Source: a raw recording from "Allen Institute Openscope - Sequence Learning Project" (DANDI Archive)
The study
Head-fixed mice on a running wheel passively watch three 2 s natural movie clips (A, B, C) while a multi-plane two-photon microscope images four visual cortical areas at two depths each. It asks whether cortical neurons come to predict a learned sequence, and whether this is common to several areas.

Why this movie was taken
It is one excerpt of many, not chosen for what it shows; it may be uneventful. Awake male mouse 690567 (144 days, Cux2-CreERT2;Camk2a-tTA;Ai93), anteromedial visual cortex (AM), 289 µm deep, 42 min into a training session (one earlier one on record), repeats 417-427 of 500. GCaMP6f in upper-layer excitatory neurons brightens when a cell fires. Left: fluorescence. Right: same field, dF/F against each pixel's median in this clip, black 0% to white +51%; steady brightness therefore disappears, and flickering speckle is noise. 142 frames, about 0.42 s apart, each averaging 4 raw frames, smoothed; 1.2 µm per pixel. Motion-corrected by the authors; no bleaching correction. Clips run back to back: A at 4.8 s and every 6 s after, B 2 s later, C 4 s later. Running (3 s means, cm/s): 36 for 0-6 s, 8 for 6-9 s, 41-59 for 9-30 s, 0 for 30-33 s, rising 14 to 48 for 33-42 s, then 0.

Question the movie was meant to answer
Which cells, if any, change brightness, when, and is there any relation to the clips or to running?

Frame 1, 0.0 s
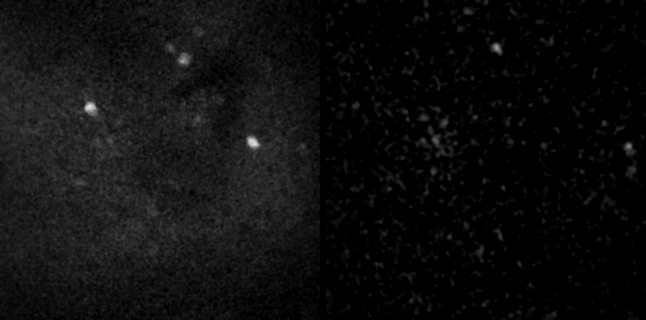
Excitatory neurons of upper cortical layers in the anteromedial visual area carry GCaMP6f here. When such a neuron fires, calcium enters through voltage-gated channels, binds the sensor and brightens the soma within a fraction of a second; the signal then decays over roughly a second as calcium is pumped out, so each frame pools spikes rather than resolving them, and events of one or two spikes often go undetected in population imaging (PMC8060029). AM receives input from primary visual cortex and other visual areas. In other mice, AM is one of the areas where activity more often falls than rises with running speed (PMC8967903). The experiment asks whether cells follow the clips, anticipate the learned A-B-C order, or track locomotion.

At this moment the mouse is running at about 36 cm/s and clip A is a little over halfway through. The population looks sparsely active. The two brightest somata and the bright one beside the vessel shadow barely register in dF/F, so they sit near or below their own median; high resting calcium, frequent firing or heavy sensor expression could each explain their brightness. The clearest rise above median, about 25%, is in a small, dim soma next to the upper bright cell, with a similar one in a faint cell near the field margin beyond the vessel-side bright cell. Both were probably firing just before or during this frame, but one frame cannot link them to clip A or to running.

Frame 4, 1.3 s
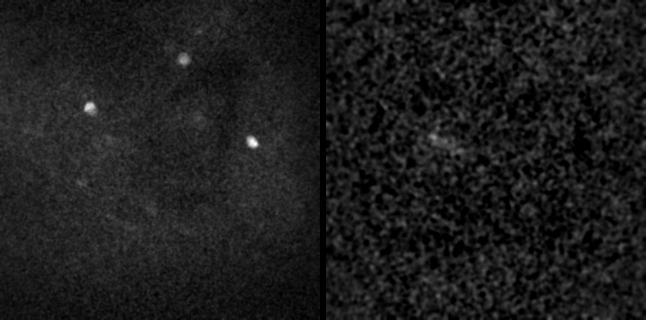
The small soma beside the upper bright cell and the faint cell at the vessel-side margin finish what look like brief calcium transients. Both fall from 20-25% above median at 0.0 s to about 10% at 0.4 s and to baseline by 0.8 s. A graded fade in two separate cells fits GCaMP6f clearing after a few spikes, although neither onset was recorded.

At 1.3 s, about half a second into clip B, the whole field brightens by nearly the same absolute amount, even in the vessel shadow and the dim margins where there is little sensor. Neuropil activity should scale with the amount of labelled tissue, so this haze is almost certainly light from the screen leaking into the detector, not a calcium response to B. The bright soma beside the vessel stays dark in dF/F, since a small added light hardly changes a bright cell.

One signal rises above that background: a compact spot with a diffuse surround, between the left-hand bright cell and the field centre, that was faintly raised at 0.0 s and now reaches about 15%. It is probably a neuron slightly out of focus. It could be answering the start of B, but one onset cannot show that.

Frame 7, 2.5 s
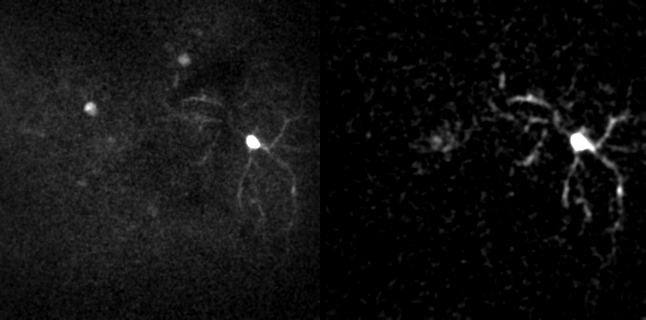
The neuron beside the vessel shadow has just fired strongly, probably a burst. Its soma was still below its own median at 1.7 s, rose as a ring at 2.1 s, and by 2.5 s exceeds the +51% ceiling. The ring suggests calcium rose first in the cytoplasm around a nucleus with little sensor, or whose calcium lags. Dendrites fanning out from the soma, faint at 2.1 s, now brighten with it by 20-50%, as expected if back-propagating spikes open calcium channels along the tree. A focus shift alone would not brighten soma and branches this much while the other two bright somata stay steady.

The compact spot between the left-hand bright cell and the field centre peaked at 2.1 s, at about 35-45%, and has halved by 2.5 s. This rise and fall, confined to one place, fits a brief bout of firing in a neuron slightly out of focus. The field-wide haze has faded as B proceeds, as light from a darkening scene would.

The burst began about 1.3 s into B, before C at 2.8 s, during running. A late response to B, anticipation of C or spontaneous firing all fit one event.

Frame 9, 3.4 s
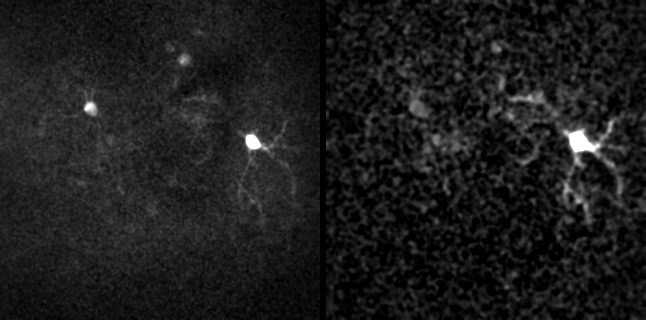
The left-hand bright neuron has fired, early in C. Its soma, flat until now, jumps about 17% at 3.4 s, eight times its usual fluctuation, and dendrites light up around it, including a pair rising side by side from one pole and others that leave its opposite side. Soma and its own branches brightening together point to a few back-propagating spikes, as in the vessel-side neuron but much smaller. The other bright somata do not jump with it and the field shows no sideways displacement, so movement is a poor explanation, though a small focus change cannot be fully excluded. C began 0.6 s earlier, so a C response is possible. The small soma beside the upper bright cell also rises again, by about 19%.

The neuron beside the vessel shadow still holds high calcium, while the signal in its dendrites recedes from a peak at 2.5-2.9 s. The hooked segment on the vessel side falls from 51% to 33% in one frame, while the soma remains above the display ceiling. Thin dendrites, with more membrane per volume, generally clear calcium faster than somata. The clipped soma cannot show whether firing continued into C.

The compact spot lingers at under half its peak, like slow decay. The haze returns with C's first second and again looks like screen light.

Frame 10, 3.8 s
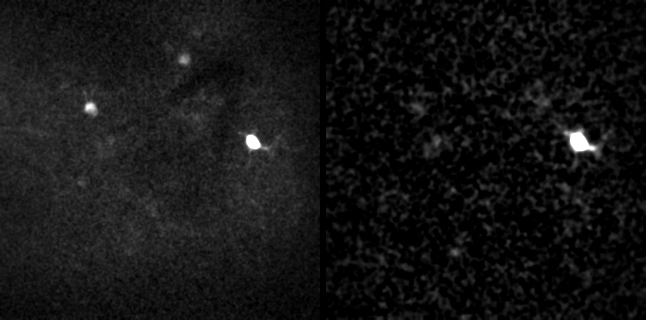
The neuron beside the vessel shadow keeps high calcium in its soma and shortest proximal dendrites, about 1 s into C, while its longer branches fade. The hooked segment drops from 33% to 11% and other distant branches to between 0 and 13%, but the thick segment next to the soma keeps about 47%. This order, thin far branches first, then proximal trunk, then soma, is what faster clearance in small processes predicts. The tissue does not shift sideways, and the decline had already begun in the previous frame, so an axial shift is not needed, though it is not excluded.

The left-hand bright cell falls to about 9%, roughly half its rise of 0.4 s earlier, and its paired dendrites remain faintly visible. A graded decline at this speed fits GCaMP6f after a few spikes and supports firing rather than movement. One response early in C could still be chance.

The active vessel-side soma is still above the +51% ceiling, more than 1 s after its burst, which fits slow decay from a large load or continued spiking into C. The compact spot is down to about 12%. The haze recedes, as screen light does later in C. No other soma clearly responds to C.

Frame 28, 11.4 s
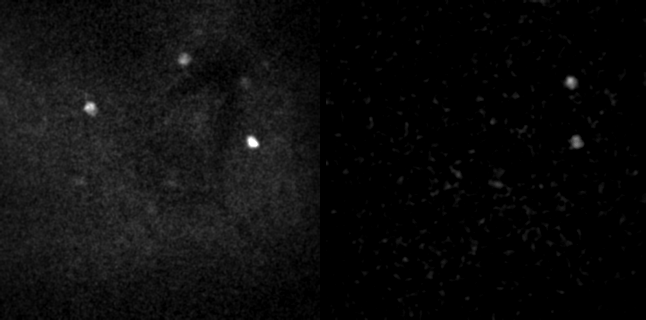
The neuron beside the vessel shadow is gradually clearing its large calcium load, with no second burst visible. Its dendrites are dark by 5.0 s, but its soma stays at the display ceiling until about 7 s and then fades to 18% by 11.4 s. This is far slower than the roughly one-second decay given at the start; a large load, binding by the sensor itself or trailing spikes could prolong it. The next B began at 6.8 s, yet the soma falls from 46% at 7.6 s to 35% at 8.8 s. A strong burst at the same late-B phase should have shown, so a reliable B or pre-C response looks less likely.

A different neuron, cut by the vessel-side margin of the field, answers C: it is at baseline at C's onset, reaches 21-25% at 9.3-9.7 s, 0.5-0.9 s into the clip, and is fading by 10.1 s. In this animal's training session three days earlier a cell at the same place brightened at the same phase of several Cs, so this is probably a visual response to that part of C, although it gave at most a doubtful rise in the first C here.

A soma at the vessel edge rises from 10.9 s and reaches about 32% at 11.4 s, 0.6 s into A and after fast running resumed. It probably fired, but one event cannot separate A from locomotion or chance. A small soma below the vessel-side bright cell also fired briefly at 5.0-5.5 s, at the start of A.

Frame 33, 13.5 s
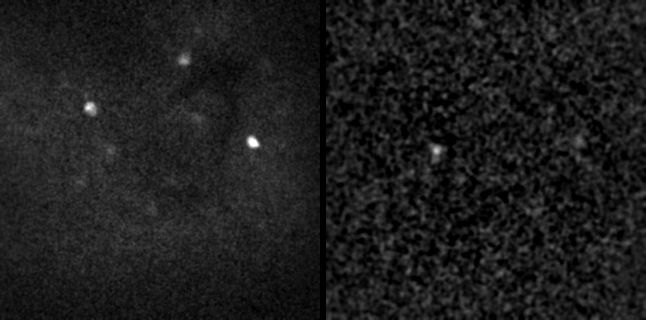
A small neuron between the left-hand bright cell and the field centre has probably fired around the start of B. Its soma is near baseline at 12.6 s, stands 24% above it at 13.0 s, about 0.2 s into the clip, and persists at 13.5 s while the bright somata hold steady. A fast visual response or firing that began just before B both fit. It lies about 13 µm from the compact spot that was active in the first B, so it is a different cell, and that spot stays silent now.

The field-wide haze has appeared by 0.5-0.8 s into three successive Bs, at very different running speeds. Random movement could not keep such time. Because it adds the same amount to the vessel shadow and the dim margins as to labelled tissue, it reflects the brightness of the clip reaching the detector, not synchronous neuropil activity.

The vessel-edge cell has returned to near baseline by 12.2 s, as after brief firing. The neuron beside the vessel shadow stays weakly raised 11 s after its burst, too long for simple calcium clearance, so sparse spiking, a very slow sensor pool in this bright cell or a focus change is likelier.

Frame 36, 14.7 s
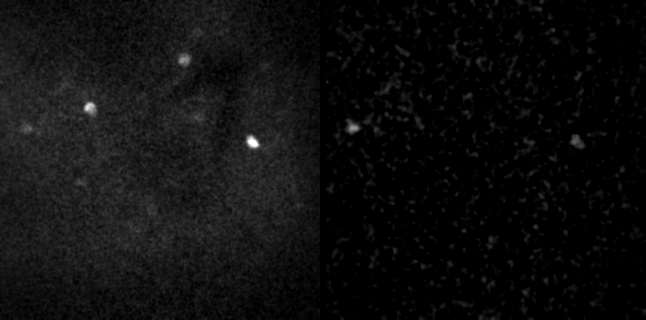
A neuron near the field margin beyond the left-hand bright cell has just fired at the change from B to C. Its soma is close to baseline at 14.3 s and about 27% up at 14.7 s, in a frame centred 0.1 s before C, while the background light dims, so added light cannot explain it. Late-B drive and anticipation of C cannot be separated when C always follows B. In this animal's random-order session four days earlier, however, the cell at this place brightened around the end of several Bs, whether A or C came next. That makes a response to the last part of B likelier than anticipation.

The small cell that fired at the start of B is nearly at baseline by 13.9 s, suggesting only a few spikes, since GCaMP6f can decay this fast after a small load.

The neuron beside the vessel shadow stays weakly raised but does not repeat its first-B burst. It has now failed to do so in two successive Bs, this time during fast running, so slow running does not explain the absence and a reliable response looks unlikely.

The haze gives way to a uniform drop below median late in B, as the screen darkens.

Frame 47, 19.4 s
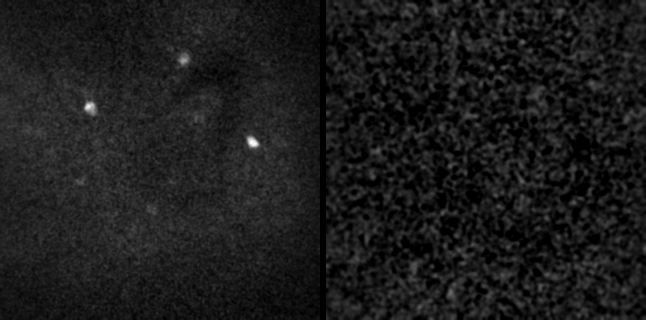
A neuron in the lower mid-field, away from the vessel, probably fired a short burst around the change from C to A. Its soma is invisible at 16.4 s, becomes the strongest dF/F signal at 16.8 s, about 40-45% up, while other somata hold steady, and leaves only a weak patch by 17.7 s, as fast GCaMP6f decay would. Firing late in C, anticipation of A, a very early A response and chance all remain possible.

By 15.6 s the margin neuron that fired at the B-C change is back at baseline. At 16.0 s, 1.2 s into C, a small soma low in the left half rises about 18% for one frame. At 17.7 s a soma about 11 µm inward of the margin neuron brightens and is gone by 18.5 s, probably a different cell. The mouse runs fast throughout, so running alone does not explain these separate timings. The neuron at the vessel-side margin that brightened early in the previous C gave no clear response to this one, so its drive by C is unreliable.

The neuron beside the vessel shadow has lost its lingering signal and stays dark during a fourth B. The haze returns about 0.6 s into that B, again as uniform added light from the screen, which barely changes this bright soma proportionally.

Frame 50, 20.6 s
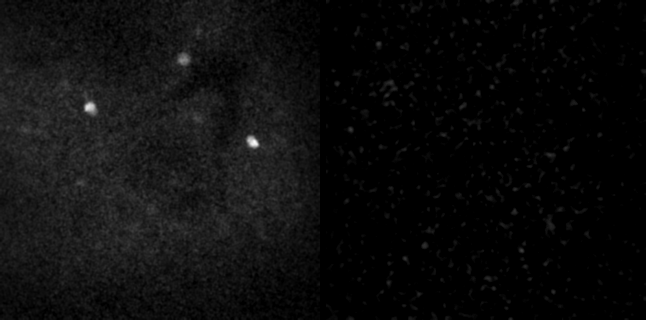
No neuron visibly fires as B runs towards its end, although the mouse is still running fast. The margin neuron that brightened at the B-C change in the previous cycle is at baseline at the same phase, so its late-B drive fails on some repeats. The small cell near the left-hand bright cell is not raised at 19.4 s, a phase at which it was still bright in the last B. The neuron beside the vessel shadow has now gone through three Bs without repeating its burst. Firing in these cells is sparse and skips repeats, so any tie to the clip must be judged over many cycles rather than one.

The whole field stays hazy until about 20.2 s, then drops below median within one 0.4 s frame, 0.2 s before C, as it did late in the previous B. The fall is the same everywhere and faster than GCaMP6f in a whole tissue would clear, so it follows the darkening scene on the screen and says nothing about the neurons.

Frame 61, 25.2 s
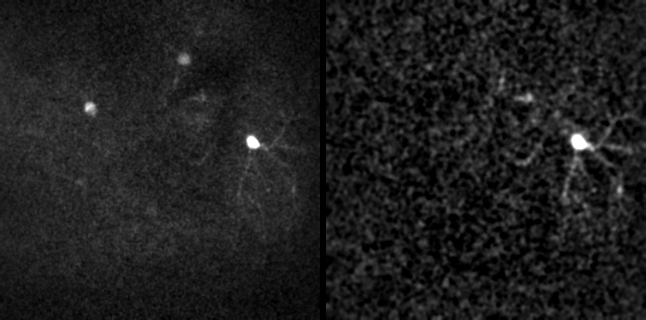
The neuron beside the vessel shadow has fired a second strong burst, its first in almost 23 s. Its soma is steady at 24.4 s and above the display ceiling at 25.2 s, about 0.4 s into B, with its dendrites lit again. The hooked segment across the shadow also returns, about 30% up, so it probably belongs to this arbor and fills with calcium when the cell bursts. The other bright somata hold steady, which argues against a focus shift. Both bursts fall in B, but three intervening Bs had none and this one comes about a second earlier in the clip, so B may raise the chance of firing without setting its time.

Before this, a soma in the lower mid-field fired the largest small event so far, 48% up at 21.9 s, 1.1 s into C, fading over about 0.8 s; the small soma low in the left half rose weakly with it, at the phase of C when it was active in the previous cycle. Early in A, at 23.1 s, the vessel-edge cell rose 34% and a soma near mid-field 27%, both fading by 24.0 s. The vessel-edge cell fired at the same phase of A two cycles ago, and the mid-field cell rose weakly then, so both may prefer the start of A while skipping repeats.

The haze at 21.5 s, early in C, shows that screen light is not specific to B.

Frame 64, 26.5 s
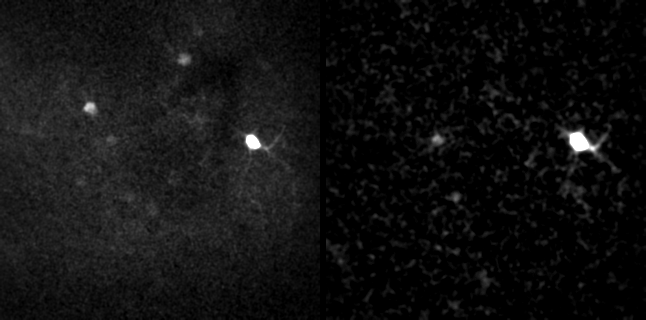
The neuron beside the vessel shadow probably kept firing after its burst began, because calcium spreads further through its dendrites. By 25.7 s the clipped area of its soma has doubled, and long branches on both sides are 20-45% up. Segments on the vessel side now trace back towards the soma, strengthening the case that the hooked piece is its dendrite.

The branches hold or weaken at 26.1 s and by 26.5 s distant ones are at about 10% or less, while the thick proximal segment keeps 47% and the soma stays above the ceiling. The field dims as the scene darkens, but the loss remains when that uniform change is allowed for. The first burst faded in the same order and at a similar speed, so fast clearance in thin dendrites is the best explanation, with no focus shift needed.

The compact spot between the left-hand bright cell and the field centre rises by 25.7 s, 0.9 s into B, and persists through the dimming, so it probably fired. It is the cell active in the first B, not the one at 13.0 s, and both its bouts began 0.5-0.9 s into B. Three Bs between them left it silent, so B-related but unreliable firing is possible. Another small soma emerges at 26.5 s; one frame leaves it tentative.

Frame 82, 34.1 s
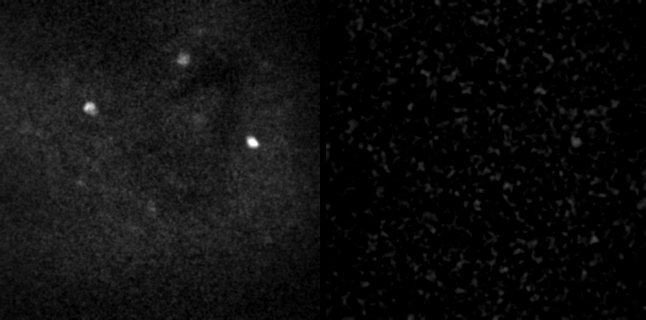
The neuron beside the vessel shadow is slowly clearing the calcium from its second burst. The dendrites have lost their signal by 27.3-27.8 s; the soma stays at the ceiling to about 30 s, then fades steadily to a weak remnant at 34.1 s, about 9 s after onset. The first burst took a similar time despite different running, so a large sensor-bound load or trailing spikes seems likelier than movement. It did not visibly burst in the B at 30.8 s.

Smaller cells now show repeats. The neuron at the vessel-side margin answers C again, about 22% up at 33.2-33.7 s, 0.4-0.9 s into the clip as at 9.3 s. The mid-field soma fires at 29.0 s, 0.2 s into A, as in the previous A. The small soma low in the left half rises at 28.2 s, 1.4 s into C, near its earlier phase. The margin cell beyond the left-hand bright cell rises weakly around the B-C change at 32.8-33.2 s. These look like visual responses that skip many repeats. By contrast, the compact spot by the left-hand bright cell fires from 29.9 s, 1.1 s into A, weakening my suggestion that it is tied to B.

Other somata fire in or near the second half of B, at 32.0-32.8 s, one of them also at 30.3 s. The mouse was stationary from 30 to 33 s, so these cells do not need running. The B haze persists without running, as screen light should.

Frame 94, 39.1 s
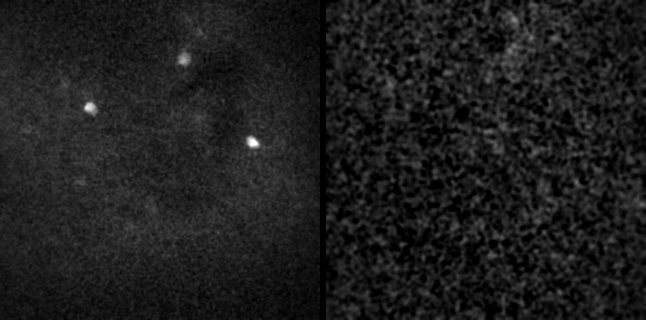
The neuron beside the vessel shadow has nearly finished clearing its second calcium load: a weak remnant persists at 34.9-35.3 s and it reaches its clip median by about 36 s, 11 s after the burst. It remains slightly above the level it held just before bursting, so the last of the load goes even more slowly. It does not visibly fire in the next B, from 36.8 s, so B remains an unreliable trigger.

The margin neuron beyond the left-hand bright cell fires again at 38.7 s, in a frame centred 0.1 s before C, rising about 19% from baseline and falling by 39.1 s. It did the same at 14.7 s, so a response to the end of B, missed on most repeats, is now better supported.

Other activity is small and scattered. A faint soma low in the left half rises 1 s into A and is gone by 36.6 s. A small soma beyond the upper bright cell, which also fired late in the C at 22.3 s, brightens 0.6 s into B. Another beside the left-hand bright cell is up at 38.3-38.7 s, and a long thin process in the lower field is briefly up at 37.9-38.3 s.

At 39.1 s, early in C, the screen haze returns with broad patches around the upper bright cell and the vessel, and that cell's soma is about 10% up, so it may be starting to fire. The deep drop at 36.6 s belongs to A's dark stretch.

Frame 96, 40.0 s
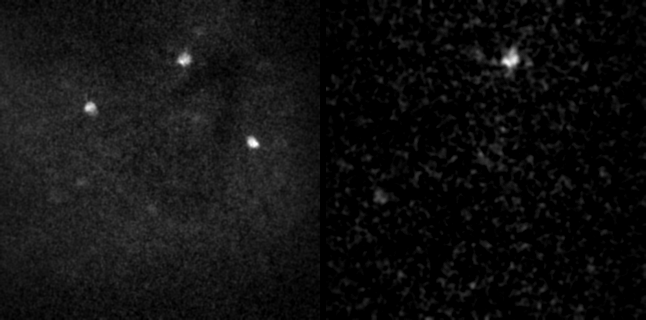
The upper bright neuron has fired its first clear burst of the excerpt. Its soma was only about 10% up 0.3 s into C, stands out as a ring 39% up by 39.5 s, and stays at about 41% at 40.0 s. The ring fits calcium rising in the cytoplasm around a sensor-poor nucleus; its replacement by an uneven, lobed signal could reflect calcium or dye filling in, or a small focus shift. Short processes brighten beside the soma, probably proximal dendrites, and a faint streak farther off fades within a frame. The other two bright somata hold steady and the background dims at 40.0 s, so neither screen light nor a general focus shift explains this.

The burst began within C, but none of the earlier Cs evoked a comparable one, so a reliable C response is unlikely. Running was fast, yet long fast runs earlier left this cell quiet. The patchy brightening around it at 39.1 s was probably its first dendritic calcium.

The small soma low in the left half rises about 14% at 40.0 s, 1.2 s into C, the phase at which it fired at 16.0 s and close to that at 28.2 s, so it is probably a weak, intermittent response to that part of C. The vessel-side margin neuron gives a weak rise at 39.1-39.5 s, in its usual C window.

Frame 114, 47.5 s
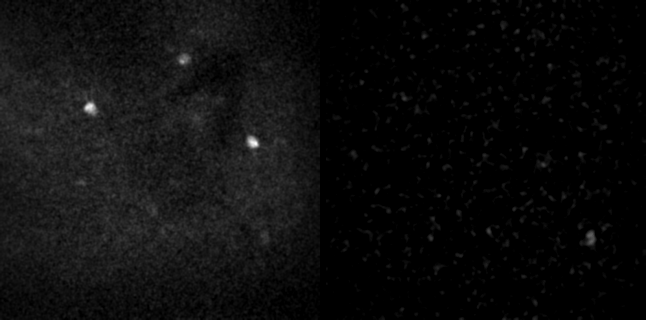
The upper bright neuron has cleared its calcium quickly: it halves in about 0.8 s, from 41% to 21% by 40.8 s, and is at baseline by 43.8 s, without a new burst in the next C. The neuron beside the vessel shadow took 9-11 s, so its slow decay probably reflects a larger load, continued spiking or different buffering.

The neuron at the vessel-side margin answers C again, 28% up at 45.4 s, 0.6 s into the clip, with the mouse at rest. This is its fourth response in the same window, counting the weaker one at 39.5 s, against several Cs without one. The margin neuron beyond the left-hand bright cell rises about 14% at 44.6 s, in a frame that ends at about C's onset, so its firing belongs to late B or precedes C. A small soma in the lower vessel-side field rises at 43.8 s, 1 s into B, and again at 47.1-47.5 s, 0.3-0.7 s into A. It probably fired twice without running, with no single clip phase, and another soma near that margin fired briefly at 40.8 s.

As the mouse stops near 42 s, a flattened spot beside the vessel-side bright neuron is visible from 42.1 to 43.3 s and a long process lower in the field at 41.7-42.5 s. The same process lit up near 38 s, so it is a real neurite, active or brought into focus by settling tissue; these signals last too long for a scanning glitch, and the field does not shift sideways.

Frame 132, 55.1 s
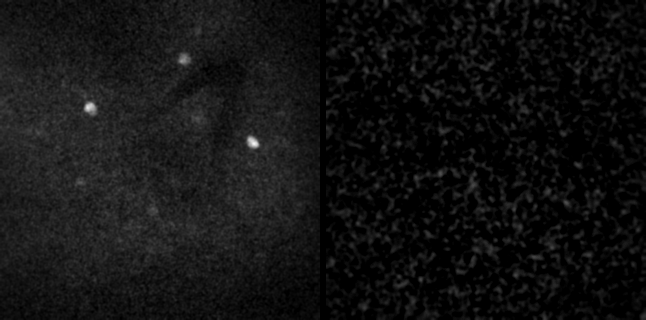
The imaged population stays mostly silent through this stretch of rest, with two exceptions. The small neuron in the lower vessel-side field is back near baseline by 48.0-48.8 s, then brightens again by 49.6 s, 0.8 s into B, and holds about 20% at 50.1 s before returning to baseline by 51.3 s. Its previous B response, at 43.8 s, came at a similar phase, so B may drive it, although it also fired early in the A at 47.1 s.

The neuron at the vessel-side margin answers C once more, about 17% up at 51.3-51.7 s, 0.5-0.9 s into the clip, and is near baseline by 52.6 s. It has now brightened in this window in about half of the Cs and at no other phase, during running and at rest, so it is a genuine but unreliable response to one part of C. In mouse V1, too, natural-movie responses are brief episodes that keep their time in the clip while varying in strength (PMC8397750).

The neuron beside the vessel shadow shows no burst. Its earlier signals lasted 9-11 s, so one like them would hardly have gone unnoticed. No large burst has followed the stop, but three bursts in the whole excerpt are too few to tie to running, and AM activity in other mice more often falls than rises with running speed (PMC8967903). The haze in B and its drop late in C continue at rest, as screen light should.

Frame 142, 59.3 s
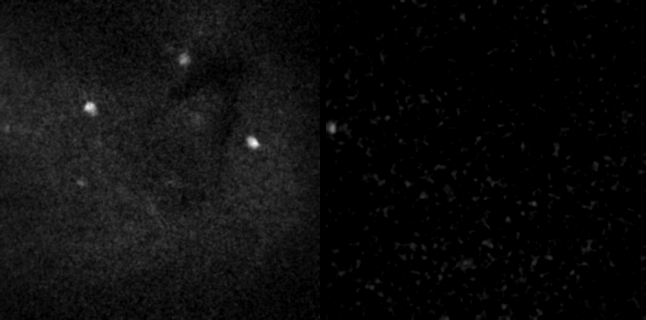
Neurons keep firing brief bouts while the mouse stays still. The cell at the vessel-side margin gives its strongest C response yet, starting at 57.2 s, reaching about 30% at 57.6 s, 0.8 s into the clip, and falling by 58.1 s. Over the ten Cs it has now brightened clearly in five and weakly in one, never outside C. It answered all three Cs since the stop and none of the three during the long fast run, which would fit reduced drive in AM during running, but so few repeats leave chance open.

A soma in the lower mid-field, absent at 57.2 s, is about 30% up at 58.1 s, 1.3 s into C, and leaves only a trace at 58.5 s. Fast decay after a few spikes fits. It lies within about 6 µm of the cell that fired at the C-to-A change at 16.8 s, so it may be the same neuron, and a local focus shift is possible. By 59.3 s, half a second into A, another soma stands out at the margin beyond the left-hand bright cell, about 23% up after a weak rise at 58.9 s, while the background is dim, so added light cannot explain it.

The three bright somata stay steady. The haze early in C and the drop late in C repeat the previous cycle, again following the screen.

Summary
Upper-layer excitatory neurons in AM report firing here as GCaMP6f calcium signals, and most of the population stays quiet. The neuron beside the vessel shadow dominates: it bursts at about 2.1-2.5 s, filling soma and dendrites with calcium, as back-propagating spikes would. The dendrites go dark within about 2 s, while the soma fades to a remnant by 11.4 s. It bursts again by 25.2 s with the same course, reaching its clip median by about 36 s. The upper bright neuron bursts at 39.5-40.0 s and clears within a few seconds. The left-hand bright neuron fires once, weakly, at 3.4 s, lighting its own dendrites. Small somata fire brief bouts throughout, running or at rest, and a few repeat at fixed clip phases. The field-wide haze and drop are screen light, not activity.

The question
The movie answers this largely. The bursts at 2.1-2.5, 25.2 and 39.5-40.0 s are clear; the small events are probable firing.

A few small cells are tied to a clip, but none fires on every repeat. One at the vessel-side margin brightens 0.4-1.3 s into C, clearly in five of ten Cs, weakly in one, and never outside C. One at the opposite margin fires around the change from B to C in about half the cycles. One low in the left half rises weakly 1.2-1.4 s into C in about half. Their alignment exceeds what shuffled timing gives anywhere in the field. The first two recur at the same phases in this animal's training session three days earlier. Two cells near the vessel and mid-field may prefer the start of A. The large bursts are not reliably clip-locked: the vessel-side neuron's two fall in B, at 1.3 and 0.4 s, and eight other Bs show none.

Anticipation is not demonstrated. In an earlier random-order session the B-C cell fired at the end of B whether A or C followed, so late B itself drives it.

All three large bursts occur during running, which fills about two-thirds of the excerpt, so this could easily be chance. Small events are about as frequent at rest. Running is neither sufficient nor required.

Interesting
1. Clip-locked cells keep their phase but skip about half the repeats. V1 cells likewise answer natural movies in brief episodes with stable timing and variable strength (PMC8397750). The margin cell answered all three Cs after the mouse stopped and none of three during the long fast run, which would suit AM, where activity often falls with running (PMC8967903). The locking is fairly certain, the running effect a guess. Many repeats sorted by running and pupil size, with omitted or reordered clips, would separate drive, state and expectation.

2. Two neurons clear calcium very differently: 9-11 s or more twice beside the vessel, while the upper cell halves in 0.8 s. Trailing spikes, a larger load or stronger sensor buffering could explain it. The difference is fairly certain, its cause is not. Cell-attached recording with imaging, comparing decay after matched spike counts, would separate these.

3. Both vessel-side bursts light the dendrites, including a hooked segment across the vessel shadow that probably belongs to this arbor, and both times thin branches fade first, then the proximal segment, then the soma. This suggests spikes invade much of the tree, perhaps supporting plasticity, and that small processes clear calcium fastest. I am fairly sure of the order; a small axial shift is not excluded. Fast volumetric imaging with a calcium-independent structural label would test it.

